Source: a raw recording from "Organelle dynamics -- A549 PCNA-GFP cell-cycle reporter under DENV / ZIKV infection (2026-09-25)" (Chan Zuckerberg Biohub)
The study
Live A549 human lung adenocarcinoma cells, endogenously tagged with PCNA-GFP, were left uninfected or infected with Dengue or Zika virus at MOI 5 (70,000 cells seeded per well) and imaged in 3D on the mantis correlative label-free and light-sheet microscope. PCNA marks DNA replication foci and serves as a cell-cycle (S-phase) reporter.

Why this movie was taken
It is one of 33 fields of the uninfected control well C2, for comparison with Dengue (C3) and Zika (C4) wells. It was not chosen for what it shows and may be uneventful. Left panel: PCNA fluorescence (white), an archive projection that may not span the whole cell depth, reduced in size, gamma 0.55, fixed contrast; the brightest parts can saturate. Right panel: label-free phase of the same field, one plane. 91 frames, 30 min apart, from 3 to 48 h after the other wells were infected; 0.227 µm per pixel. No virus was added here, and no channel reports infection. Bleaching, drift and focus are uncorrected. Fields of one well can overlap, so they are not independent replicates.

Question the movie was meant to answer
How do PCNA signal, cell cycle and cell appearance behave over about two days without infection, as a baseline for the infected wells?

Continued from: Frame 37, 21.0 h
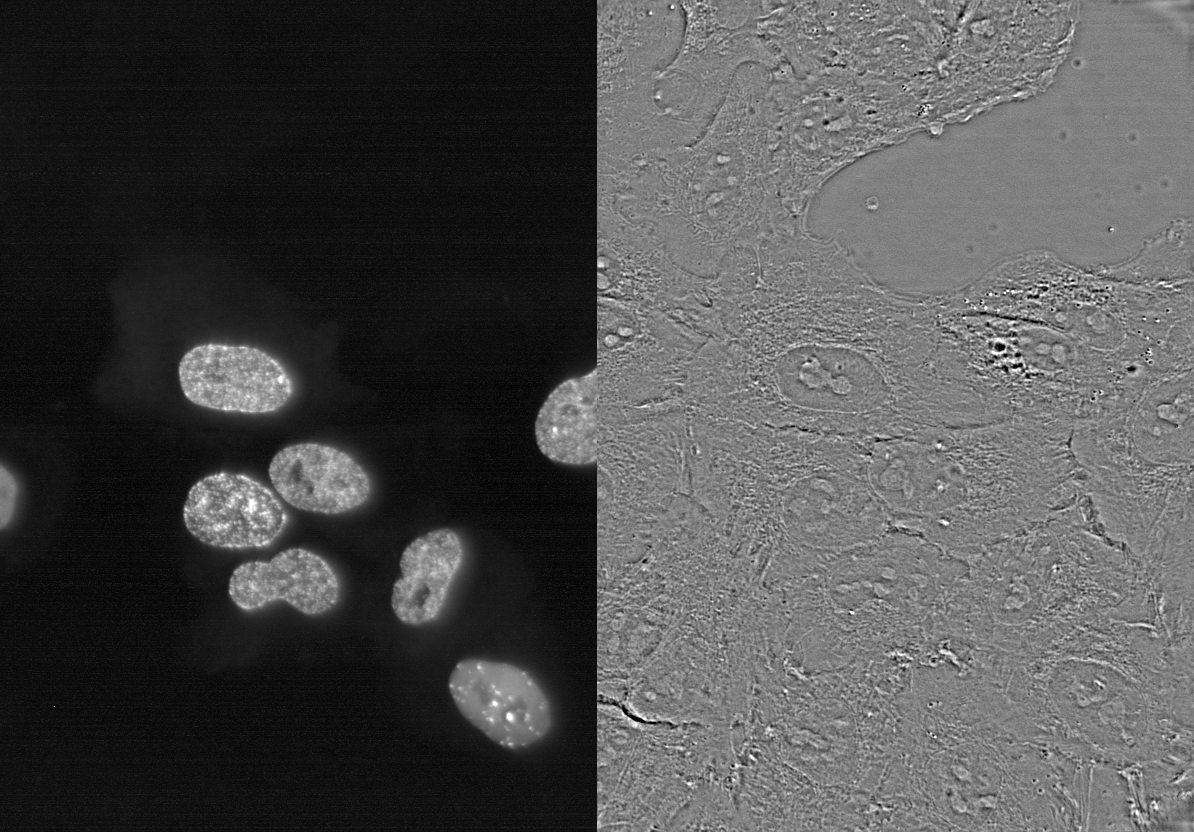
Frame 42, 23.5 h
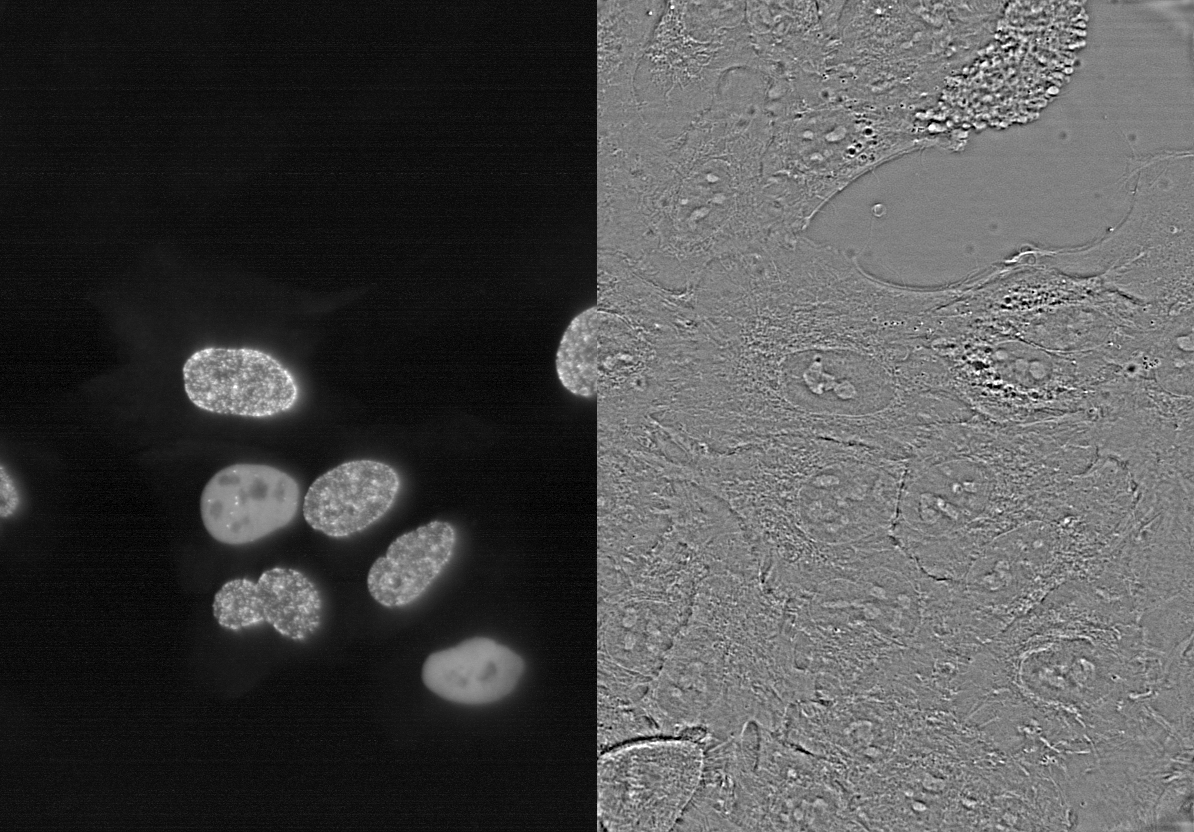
The oval nucleus ends a long S phase. Its PCNA collects into ever brighter, more separate clusters until 23.0 h, as expected for late heterochromatin, then within half an hour nearly all is released, leaving a few spots around dark nucleoli. As the upper daughter, it spent about 13.5 h in S phase. The lowest nucleus loses its last foci by 21.5 h and is still diffuse at 23.5 h, so its G2 has already reached 2 h, about the upper limit estimated for the earlier pair.

The left-edge nucleus, diffuse for hours, shows foci by 21.5 h: it has probably entered S, about 11 h after its mother divided. The lobed nucleus, the elongated cell and the two central nuclei gain sharper, more peripheral foci, consistent with mid S.

Cells without detectable PCNA keep dividing. Two below the bright group round at 22.0 and 22.5 h, each with a bar-like chromosome plate, and are flat again half an hour later. At the sheet edge, another rounds at 22.5 h and by 23.0 h has become adjoining, heavily blebbing bodies that persist at 23.5 h. Division is the likelier reading, because earlier daughters also blebbed, but only respreading would exclude death.

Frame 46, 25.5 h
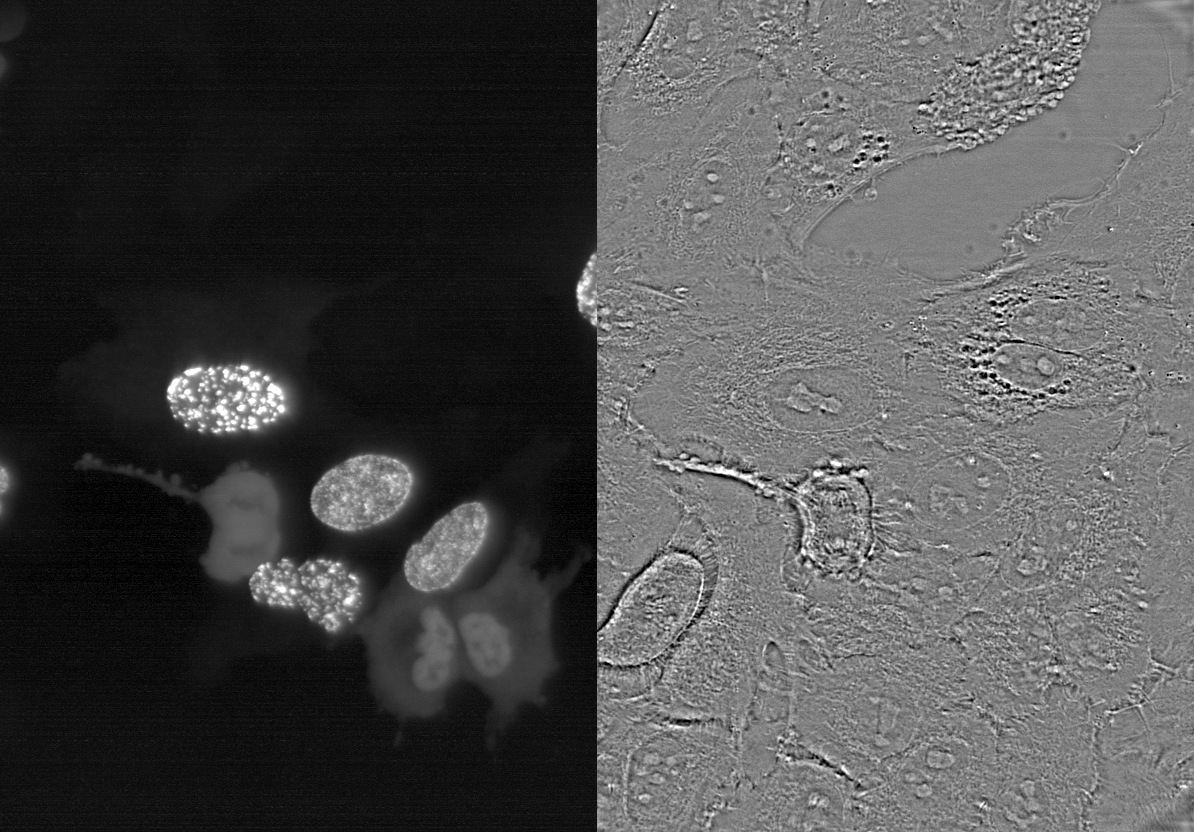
The lowest cell completes division, and the oval one, the upper daughter, follows. In the lowest cell, PCNA fills the cell body by 24.5 h, two blebbing daughters stand apart at 25.0 h, and both have rebuilt nuclei while respreading at 25.5 h, one of them irregular. Its G2 therefore lasted about 2.5–3 h, longer than the earlier pair's.

The oval cell loses its last foci by 24.0 h; its nucleoli blur at 25.0 h, as expected when they disassemble in prophase. By 25.5 h it is rounded, waisted and trailing a long process, with faint dark bands that may be separating chromosomes, from which PCNA is excluded. It ran a full cycle in about 22 h.

The elongated and lobed nuclei move into late S, their PCNA gathering into large, bright clusters on darker nucleoplasm; the elongated one, which started later, now looks further on. The central nuclei remain finely speckled.

The blebbed cells at the sheet edge spread somewhat, and a nuclear outline with nucleoli becomes visible in one of them, which favours slow respreading after division over death; the other stays granular.

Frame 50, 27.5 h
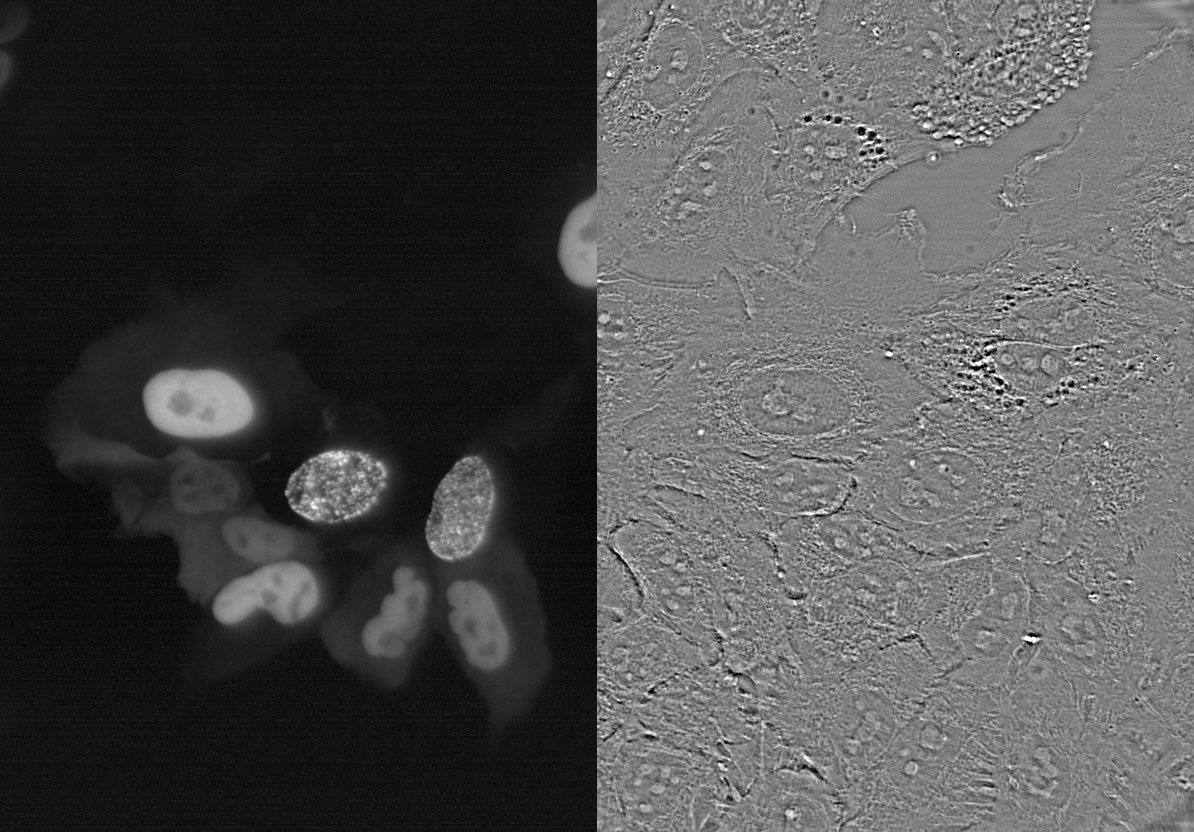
Three late-S nuclei finish replication in turn, and the oval cell completes division. The elongated nucleus releases its clustered PCNA by 26.0 h, keeping tiny spots that are gone by 27.0 h. The lobed nucleus follows by 26.5 h, and the nucleus at the right edge by about 27.0 h. All three then look even around dark nucleoli, as expected in G2. The elongated cell's S phase took about 13 h and the lobed cell's about 15.5 h, so the lobed cell finishes later despite starting first.

The oval cell's two blebbing daughters are already spreading at 26.0 h, supporting my reading of its dark bands as separating chromosomes. PCNA gradually becomes clearer in their nuclei, as it does in the older pair, where one nucleus stays irregular.

The two central nuclei gain sharper, more separate foci, the upper one leading, consistent with mid S. A cell without detectable PCNA rounds and becomes two rounded bodies by 26.0 h, then flattens, probably after dividing. Spreading neighbours narrow the gap.

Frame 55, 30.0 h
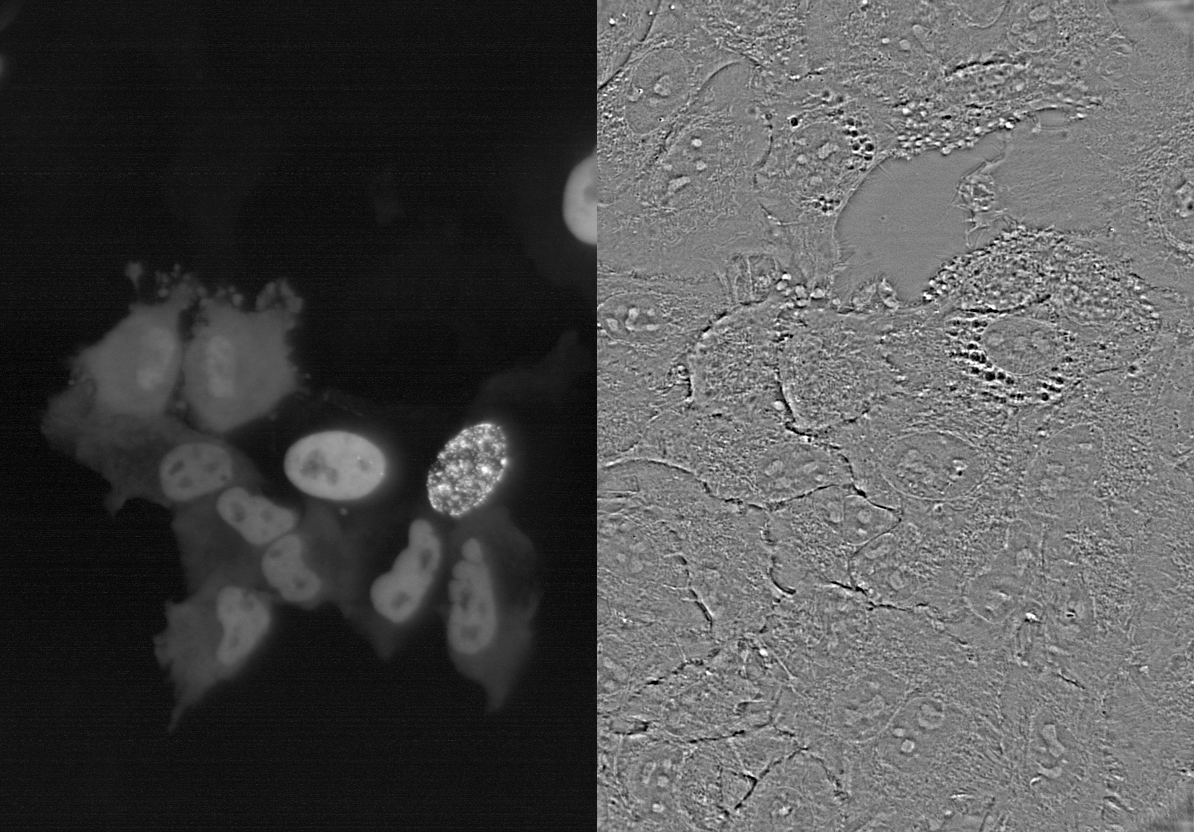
The lobed and elongated cells complete their cycles. The lobed cell enters mitosis by 28.0 h, about 1.5 h after finishing replication, and separates into two daughters by 28.5 h; its misshapen nucleus blocked neither replication nor division, and its whole cycle took about 25 h. The elongated cell rounds by 29.5 h with a dark central bar, probably a metaphase plate excluding PCNA, and by 30.0 h its two blebbing daughters are spreading while PCNA returns to their forming nuclei.

The upper central nucleus gathers PCNA into large late-S clusters until 29.0 h, releases most within half an hour and is even by 30.0 h, so its S phase took about 14.5 h. Its neighbour is only now developing separate clusters. The right-edge nucleus remains diffuse after about 3 h in G2.

In the pair born at 25 h, the nucleus that first looked smoother grows lobes and by 29.0 h bulges out a small PCNA-filled body, so its envelope deforms in G1, well after mitosis.

One granular sister rounds at 29.0 h with a central bar and is two adjoining bodies at 29.5 h, while the other stays flat. They were therefore separate cells, and the divider's cycle took about 23 h.

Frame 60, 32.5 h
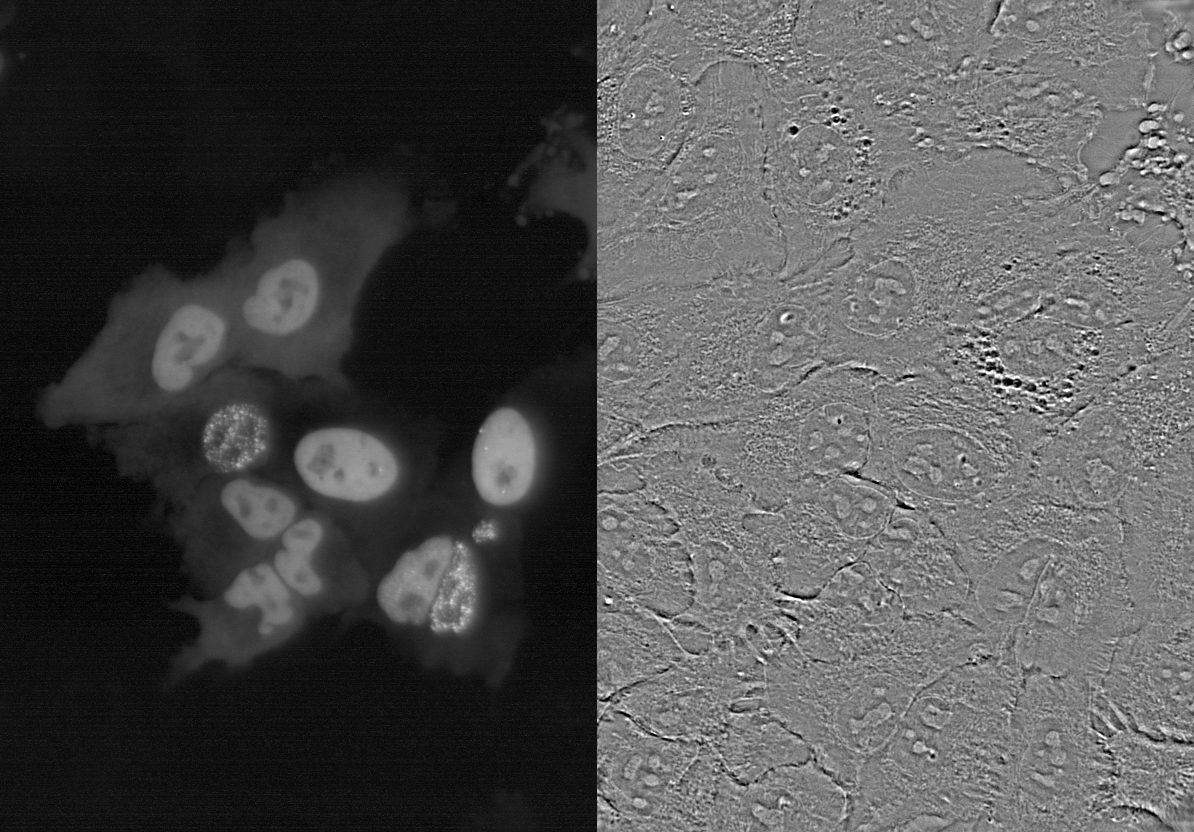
The last bright nucleus from the earlier S-phase wave, the lower central one, finishes replicating, while the next generation begins. Its PCNA gathers into fewer, brighter clusters until 31.5 h, then most is released by 32.0 h, leaving tiny, mostly peripheral spots that fade further by 32.5 h; its S phase lasted about 16–16.5 h. Its upper neighbour stays diffuse, so its G2 has reached about 3 h.

Two young nuclei enter S: a rounded one in the left cluster by 32.0 h and, by 32.5 h, the one of the right-hand pair that bulged out a small body. That body now looks separate and gains foci together with its parent nucleus, so it evidently contains DNA, recruits PCNA and receives the same S-phase signal. Having budded in G1, it is more likely a nuclear bleb than a micronucleus left by a lagging chromosome. The sister nucleus remains diffuse.

The elongated cell's daughters concentrate PCNA in rebuilt nuclei by 30.5 h and spread, narrowing the gap. The blebbed cells at the sheet edge flatten by 31.5 h with nucleoli visible, so they survived. The right-edge cell rounds by 32.0 h, then blebs with PCNA throughout its body, consistent with mitotic exit after nearly 5 h in G2.

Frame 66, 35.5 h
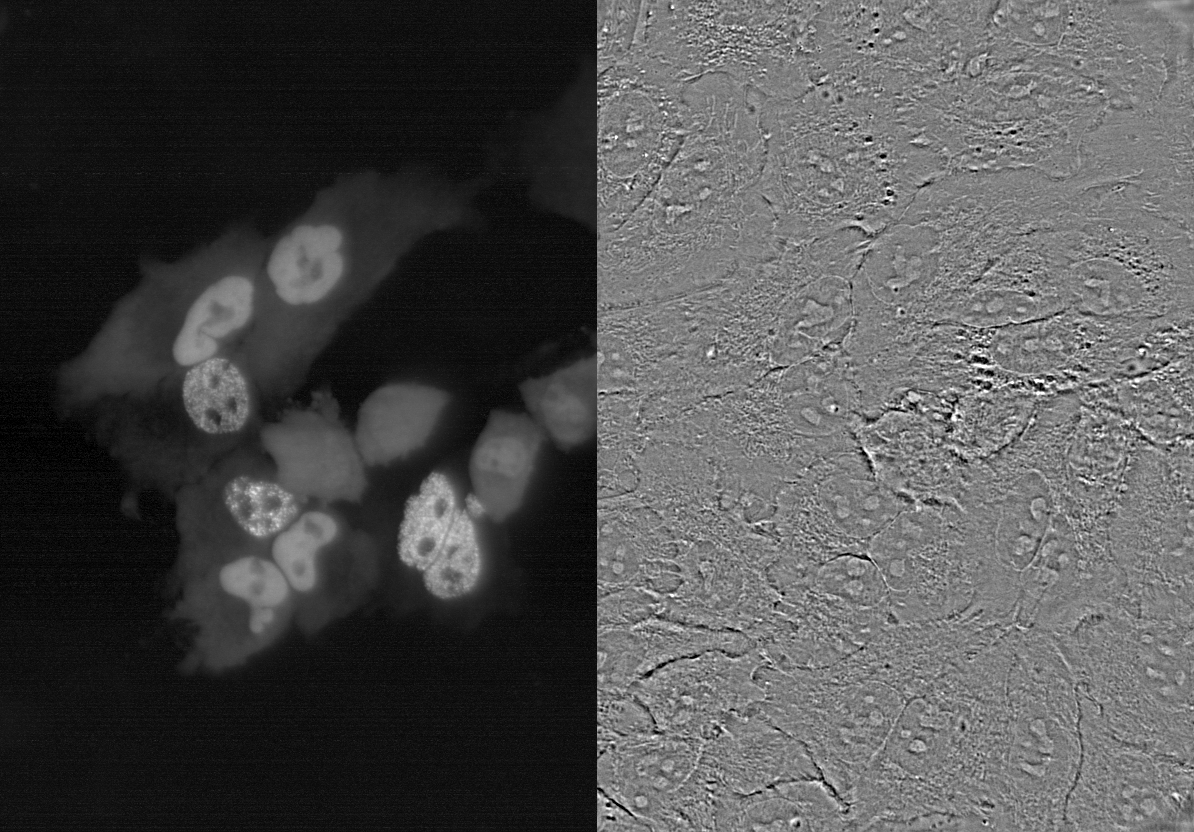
The two large G2 nuclei of the central pair divide about an hour apart. The right-hand one loses its last peripheral spots by 33.5 h, so its G2 was short. It has rounded by 34.0 h with PCNA throughout the cell, and by 34.5 h has two daughters with darker centres, probably condensed chromatin still excluding PCNA. By 35.5 h those centres are brighter than the cytoplasm, consistent with rebuilt envelopes and resumed import. The left-hand cell shows a dark metaphase bar at 35.0 h, after about 5 h in G2, and has become two blebbing, spreading daughters by 35.5 h.

The next generation keeps starting S phase. The sister of the budded nucleus gains foci by 33.0 h, only about half an hour behind; both become finer-grained by 35.5 h. The small body keeps its foci and at 34.5 h is drawn to a point toward its parent nucleus, so a thin tether probably still joins them. In the left cluster, a second nucleus opens with coarse foci at 35.5 h, over 3 h after its rounded sister. The nuclei below it and in the elongated cell's daughters stay diffuse, presumably in G1.

The right-edge cell's blebs subside as it spreads, supporting mitotic exit rather than death.

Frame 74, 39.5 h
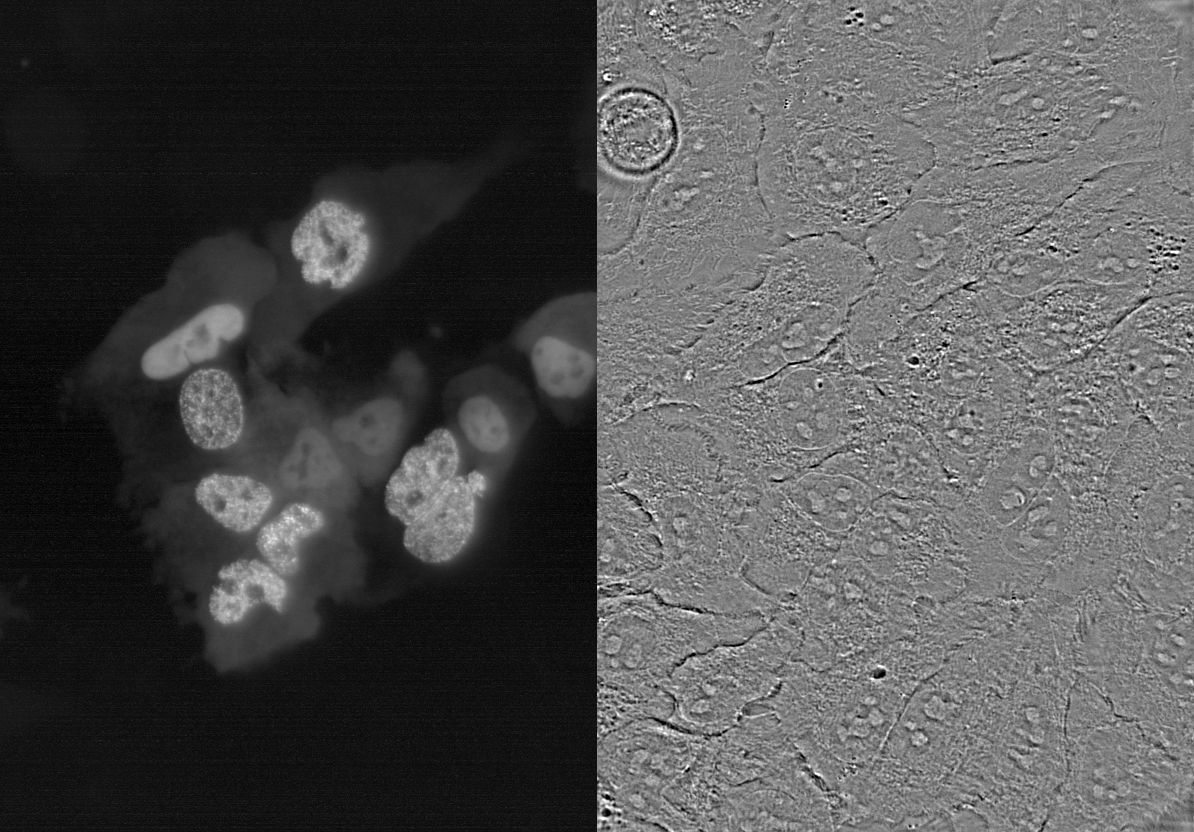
The second generation keeps entering S phase, although the cells now form a nearly continuous layer. The upper right of the elongated cell's daughters is diffuse at 37.0 h and packed with coarse foci by 37.5 h, after a G1 of about 7.5 h; its sister is still diffuse at 39.5 h, so their timing has diverged by at least 2 h. In the left cluster, the lowest nucleus follows by 37.5–38.0 h and the bent one beside it by 39.5 h. The older S-phase nuclei become or stay finely speckled, and the small body beside its parent nucleus keeps its foci.

The central pair's four daughters flatten, and PCNA becomes clearer in their nuclei by 37.0 h as import resumes; all remain diffuse, as expected in early G1.

The vesicle-rich granular sister, flat while its twin divided near 29 h, rounds at 36.5 h, is two blebbing bodies at 37.0 h and then flattens. Its cycle took about 31 h against its twin's 23 h. In the upper sheet, one weakly labelled cell rounds at 38.5 h and is two bodies at 39.0 h; a separate neighbour, flat until then, rounds at 39.5 h, probably entering mitosis.

